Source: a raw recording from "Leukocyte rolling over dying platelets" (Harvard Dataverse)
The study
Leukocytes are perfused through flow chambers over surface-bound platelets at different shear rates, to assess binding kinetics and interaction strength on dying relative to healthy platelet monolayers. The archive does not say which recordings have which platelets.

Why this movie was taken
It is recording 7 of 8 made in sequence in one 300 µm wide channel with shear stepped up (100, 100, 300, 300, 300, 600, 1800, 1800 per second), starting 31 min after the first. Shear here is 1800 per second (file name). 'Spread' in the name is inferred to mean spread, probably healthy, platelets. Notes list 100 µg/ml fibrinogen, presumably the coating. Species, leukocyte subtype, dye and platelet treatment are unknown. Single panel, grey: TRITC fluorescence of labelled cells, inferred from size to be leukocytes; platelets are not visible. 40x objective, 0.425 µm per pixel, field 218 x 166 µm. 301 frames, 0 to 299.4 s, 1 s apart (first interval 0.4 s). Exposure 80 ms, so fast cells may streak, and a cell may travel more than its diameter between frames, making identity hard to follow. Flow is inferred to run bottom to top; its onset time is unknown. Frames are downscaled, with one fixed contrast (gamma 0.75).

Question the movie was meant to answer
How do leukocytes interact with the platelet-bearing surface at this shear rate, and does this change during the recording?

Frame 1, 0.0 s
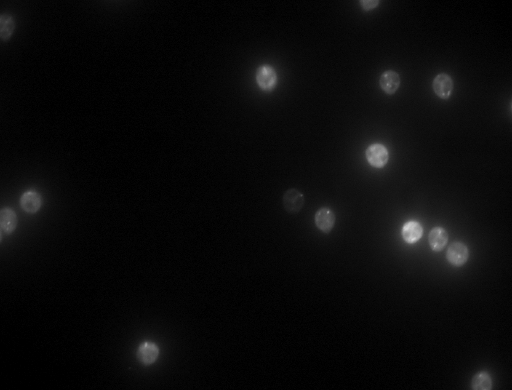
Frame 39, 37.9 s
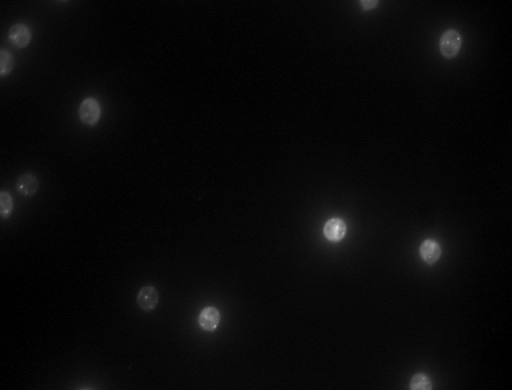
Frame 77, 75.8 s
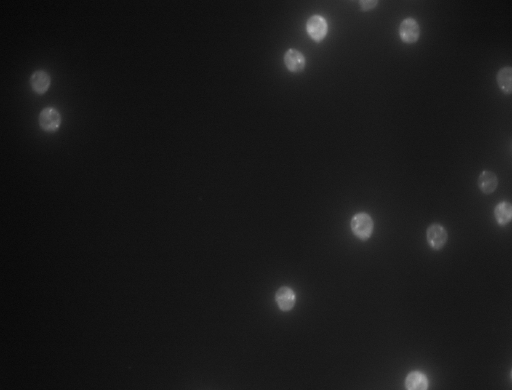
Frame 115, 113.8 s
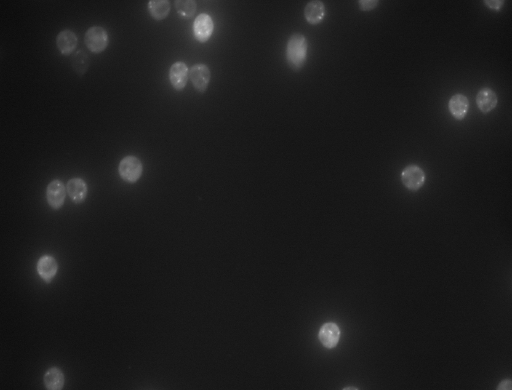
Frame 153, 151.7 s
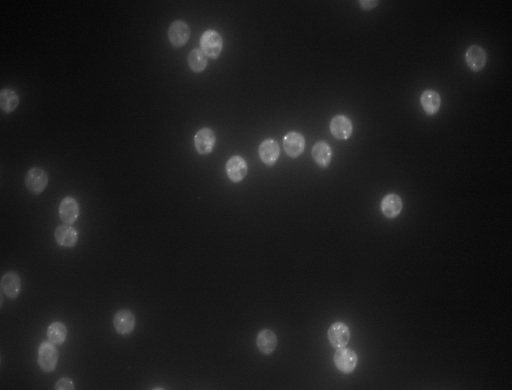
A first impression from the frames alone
Fixed map of strong and weak braking patches that successive cells re-read. Different leukocytes slow to about 6-7 µm/s or run at 15-25 µm/s at the same places. The map matches between the two halves of the movie and partly matches the earlier 600 per second recording. It works like a functional footprint of an unseen platelet layer. Patchy platelets or patchy platelet P-selectin is the leading guess; surface relief is an alternative.

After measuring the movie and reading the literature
Rolling white blood cells share a sticky-spot map
White blood cells rolling one after another over the same surface, thought to carry platelets, slow down and speed up at the same fixed spots (422 of 435 cells tested), so their paths draw a stable map of the unseen surface at high flow, though slower-flow films of the same place did not show that map.

The cause of this pattern could not be tested: platelets are invisible, no ligand was stained or blocked, surface height is unknown, and there is no bare-surface, dying-platelet or second-field film. One available test came out partly against a constant map, and is given below.

What is seen is clear. Leukocytes rolling at 1800 per second change speed according to where they are. Of 435 cells with enough steps, 422 follow the map made from the other cells, against 48% by chance. Maps from separate sets of cells agree (odd v even r=0.77, early v late 0.78-0.79, dim v bright 0.72), while rolling each cell's record along its own path gives about zero. The map explains 27% of step variation and median speed doubles from 7 to 14 µm/s between its extreme fifths, so most variation is still something else. Patches are about 10 µm wide and show no clear fading over 250 s.

Could the processing make this? The kernel averaging smooths the picture but each test predicts single steps of cells left out. The result holds with no speed corrections (r=0.52), in isolated cells, and in occupancy, which needs no linking (r=-0.75). Chosen extreme spots near 5 and 20 µm/s are flattered by selection. Edge bias was found and cropped.

At 600 per second, 75 of 86 cells follow the 1800/s map. At 300 per second they do not: 18 of 30 and 6 of 18 cells. Low cell number is not the reason in the first of these, since the 600/s film cut to the same 48 cells still gives r=0.28-0.42 against 0.07. The later 300/s film weakly resembles the 600/s one. Either the surface changed with time, or slower rolling is governed by other features; shear and time rise together here and cannot be separated.

Cells also drift slightly towards the slower side just ahead (r=-0.17 ahead, -0.02 behind), in early-to-late tests and at 600/s. This is an average tendency: 309 of 435 cells, and 66% of steps at the strongest gradients. It favours sticky patches over bumps, but hollows and unlabelled residue remain open.

The nearest known result I opened is rolling along printed P-selectin edges (PMC3110418). What is left as new is a map read blind from successive cells on an unpatterned, presumed platelet surface. The record reports none of it. This is one field of one channel. The useful test is to stain platelets and P-selectin in the field afterwards, correlate with the map, and return to 300 per second after 1800 to separate shear from time.

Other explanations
1. Surface relief or attached unlabelled cells or aggregates acting mechanically; about 18%. For: would be fixed; platelets have height. Against: cells drift towards slow zones rather than away, and cell contrast and brightness hardly follow the map (r=0.03, -0.05; a weak height test). Hollows are not excluded, and 126 of 435 cells do not lean to the slow side.
2. Material left by earlier leukocytes between the films; about 10%. For: the 1800/s map is found at 600/s but not at 300/s, as if it formed or changed later. Against: it is already set in the first 150 s, and static background shows no relation to it (r=-0.008, null sd 0.04). Unlabelled residue is not excluded.
3. Tracking, averaging, crowding or edge artefact; under 2%. Edge bias was real and was cropped out. The map survives without corrections, in isolated cells, in link-free occupancy and in a separate film.
4. Flow pulses or fast and slow cell types; under 1%. Both were removed, and early/late and dim/bright cells agree.

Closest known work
NEAREST, opened at passages: PMC3110418. HL60 cells on printed P-selectin bands track along inclined edges and are deflected sideways. Same: fixed adhesive layout sets path. Left as new here: a fixed map recovered blind from successive cells on an unpatterned, presumed platelet surface, with weak drift towards slow ground.
PMC5349612 (opened at passages): patchy adhesion on the rolling cell's own surface, from rotation and footprints; patches belong to the cell, not the substrate.
PMC8280113 (opened at passages): tethers, slings and ligand clusters on E-selectin; no shared substrate map in the passages read.
PMC7548125 (opened at passages): selectin clustering supports rolling; no per-location speed in the passages read.
PMC4928115 (abstract opening only): tether breaks cause forward microjumps; no substrate map there.
Older work on neutrophil speed fluctuation over endothelium is remembered only, and a search did not find it, so earlier reports of location-fixed slowing may exist.

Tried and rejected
- Uncropped maps had false fast bands at the top and bottom edges and overstated matches between films (600/s v 1800/s 0.715; 300/s spread5 v 1800/s 0.44). After cropping the 300/s match vanished.
- My first account blamed thin sampling for the 300/s mismatch; subsampling the 600/s film to the same cell count argues against that.
- Longer 24-px transits did not recover a 300/s to 1800/s match; 300/s spread4 gave a negative value against 600/s (-0.193, null sd 0.052) and -0.251 (null sd 0.169) against spread5, on 21 tracks, which I do not interpret.
- Background residue: no correlation.
- Cell height or focus over slow spots: no useful signal.
- Fast spots as sites of jumps within one exposure: not reliably commoner there (p=0.03 at one threshold, 0.17-0.96 at others; some are touching cells).
- At single 600/s spots agreement is uneven: one strong slow spot, (389,191), was fast at 600/s (relative speed 1.56, 2 steps).

